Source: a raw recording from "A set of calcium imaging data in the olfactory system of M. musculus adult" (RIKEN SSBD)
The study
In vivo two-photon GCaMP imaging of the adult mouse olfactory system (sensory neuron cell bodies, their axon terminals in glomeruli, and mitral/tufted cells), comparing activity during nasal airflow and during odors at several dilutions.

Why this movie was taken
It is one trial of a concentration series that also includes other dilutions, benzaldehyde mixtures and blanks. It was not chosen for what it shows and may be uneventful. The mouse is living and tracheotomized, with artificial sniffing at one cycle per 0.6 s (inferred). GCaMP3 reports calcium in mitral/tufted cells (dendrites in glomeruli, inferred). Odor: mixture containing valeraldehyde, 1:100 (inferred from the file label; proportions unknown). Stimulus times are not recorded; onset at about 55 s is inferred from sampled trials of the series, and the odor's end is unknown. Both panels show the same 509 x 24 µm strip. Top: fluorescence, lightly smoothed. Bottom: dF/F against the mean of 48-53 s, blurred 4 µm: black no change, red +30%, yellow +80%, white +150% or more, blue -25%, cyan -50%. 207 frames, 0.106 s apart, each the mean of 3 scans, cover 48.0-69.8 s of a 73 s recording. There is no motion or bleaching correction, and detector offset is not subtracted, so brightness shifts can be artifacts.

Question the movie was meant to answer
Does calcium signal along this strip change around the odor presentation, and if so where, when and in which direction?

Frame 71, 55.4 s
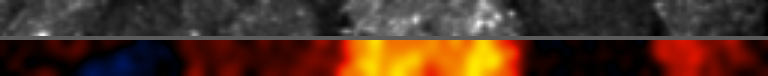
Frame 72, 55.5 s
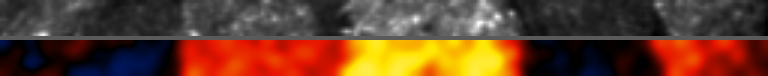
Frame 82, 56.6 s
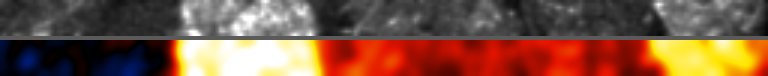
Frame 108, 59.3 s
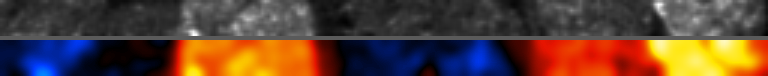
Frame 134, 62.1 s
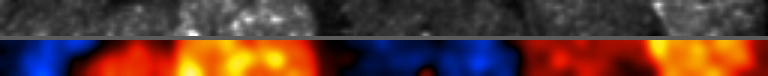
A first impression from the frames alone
The order of change at the probable odor end roughly mirrors the order of recruitment. Seen: strong recruitment runs first responder (55.3 s), second glomerulus (about 0.2 s later), far-end tufts (90% by 56.6 s), intervening territory (from 56.0 s, building to 60.8 s). The off sequence runs intervening collapse (60.8-61.9 s), far-end fall (62.1-63.5 s), second-glomerulus rebound (62.6 s), first-responder pulses returning (63.1 s). The earliest glomerulus also adapts fastest and the latest one builds longest. Inference: nasal concentration rises and then falls, each glomerulus has its own sensitivity window, and the most sensitive ones are overdriven in the middle and return last. Caveats: far-end tufts began weakly at 55.4 s, before the second glomerulus was strong; there are only four territories; the mixture may act on them through different components.

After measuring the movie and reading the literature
Mirrored on and off order in one trial
In one strong-odor trial, four smell-processing patches of a mouse's brain changed at the probable odor end in nearly the reverse of the order in which they had become strongly active, but none of three other odor trials showed the full pattern, and the patch that came back last also rose late in trials where the odor had not silenced it.

The missing test comes first: there is no repeat of the 1:100 condition, and no measure of odor in the nose. The full mirrored order is seen in 1 of 4 odor trials and its cause is untested.

In that trial the glomeruli do not switch off together. The intervening territory loses half its signal at 61.5 s, the far-end tufts at 62.2 s, the second glomerulus rebounds at 62.6 s, and the first responder's breathing-locked pulses reappear near 63 s, reaching half height by 63.6-64.0 s. Substrips agree, borders are sharp and signs differ. Frame averaging makes gaps below about 0.2 s unsafe but cannot create a 2.25 s sequence.

How well this mirrors recruitment depends on the definition. By time to half peak the reversal is exact, one order in 24. By first detectable rise the far-end tufts start no later than the second glomerulus, and four orders in 24 do as well. The off list also joins falls to rises, and a late-recruited territory at x 105-172 does not switch off at all.

The other trials support a sensitivity ranking. The first responder starts first or joint-first in 4 of 4 odor trials and falls last in the 2 where a fall can be scored. It is silent at 1:100 and pulses strongly at 1:8100. Such non-monotonic responses of sensitive glomeruli are described in PMC11908152.

The proposed cause fares less well. The first responder rises late in 4 of 4 odor trials, by 0.42-0.95 against 0.07 in the blank, though it had been silent in only one. A late return therefore does not need overdrive, although recovery at 1:100 may be a different event from the later rises elsewhere. Nor does the strip pass back through its low-concentration state: after 1:100 the second glomerulus stays high while the first responder reaches only about +0.2, against +1.2 during 1:8100. Adaptation could explain that, as an added assumption.

I favor glomerulus-specific offset responses, stepped by sniffs and prolonged after strong odor. Against this, the spread of off times clearly grows with the strong stimulus, the first responder's rise time varies by 1.4 s between trials, and an inverted post-odor pattern is plain only at 1:8100.

Persistent, inverted offset states in mouse mitral/tufted glomeruli are reported in PMC13066794, whose authors call mixtures and concentration ranges untested. What remains here is a single-trial ordering within that known kind. The likely source paper could not be opened.

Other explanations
1. First reader's model: nasal concentration rises and falls through sensitivity windows. About 0.25 as main cause. FOR: G1 first or joint-first in 4 of 4 odor trials and last to fall in 2 of 2 scorable. G1 is silent at 1:100 (-0.16, respiratory amplitude 0.003) but pulses at 1:8100 (+1.17, 0.317). D, barely driven at 1:8100 (+0.05) and strongly at 1:100 (+1.18), falls first. AGAINST: a passive fall back should pass through the 1:8100 state. After 1:100, G2 stays at +1.4 to +1.9 while G1 is only +0.08 to +0.21 (not +1.17) and L1 is +0.41 (not -0.14) to 69.9 s. Adaptation could rescue it; not testable here.

2. Coincidence or choice of event definition. From 1 in 24 to 4 in 24 by definition of onset, before counting the choice between falls and rises. Contributes to the mirror; does not explain away the events. About 0.12.

3. Residual odor alone. May hold G2 up after 1:100. Does not explain G2 and E below baseline with D, L1 and G1 up after 1:8100.

4. Artefact of motion, bleaching, projection, averaging or display: <0.03. Three-scan averaging gives 0.106 s frames and the one-sniff smoothing used for half-times blurs by up to 0.6 s, so E versus G2 order and gaps under about 0.2 s are unsafe. It cannot create a 2.25 s sequence with opposite signs and sharp borders, also visible in unsmoothed traces. The excerpt ends at 69.8 s, so full recovery is unseen.

5. Different mixture components, or lateral inhibition between glomeruli. Not excluded.

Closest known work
PMC13066794 (opened, passages read), 2026, nearest: mouse mitral/tufted glomeruli, 5 s odors; ON and OFF ensembles nearly exclusive and anticorrelated, persistent OFF states, rebound excitation after suppression. Same: inverted post-odor state, plain here only at 1:8100. Differs: awake mice, single odors at fixed concentration; the authors say mixtures and concentration ranges are untested. Left as new: a mixture at two dilutions under artificial sniffing, and the on-versus-off order of individual glomeruli, which I did not see in the passages read.

PMC11908152 (opened, passages read), preprint 2025: increasing-then-decreasing concentration responses in nearly half of mitral/tufted glomeruli, stronger in more sensitive ones, explained by intra- and interglomerular inhibition. Same: G1 strong at 1:8100, silent at 1:100. Differs: no off sequence in the passages read.

PMC5684307 (opened, passages read): most sensitive glomeruli recruited earliest. Same for onset; offset not treated in those passages.

PMC6397952 (opened, passages read): some mitral/tufted cells signal concentration increments or decrements. Related; not glomerular order.

PMC3578271 (not opened; abstract opening): juxtaglomerular cells code odor onset and offset.

PMC4585128 (not opened; abstract opening): habituation of glomerular responses reflects reduced peripheral input.

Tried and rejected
Substrip replication: event times hold to about 0.1 s (G1 0.4 s). Onset thresholds of 3, 4, 6 SD, absolute and fractional: G1 first or joint-first in all; E versus G2 order changes with definition. Fall fractions of 30, 50, 70%: E, G2 and G1 reorder within a few tenths of a second at low fractions, e.g. Val 1:8100 at 30% is G2, E, G1 and at 70% E, G2, G1. Blank and sliding-window null for the late G1 rise: passed. Retrace test: no return through the 1:8100 state; six-region correlations there were not relied on; the post-1:100 state does stay similar to the late 1:100 odor state (0.65-0.99). Corrections to my first version: Bz 1:900 G1 had no real fall, so its tau of +0.33 is withdrawn as evidence against the mirror; the exact half-peak mirror was missing. Automatic half-times where no real change exists (D outside Val 1:100, G1 fall in Val 1:100) were ignored. The blank shows a small E transient (+0.31 at 56.7 s), unexplained, so weak E onsets need care. Source paper searches failed; quota ran out.

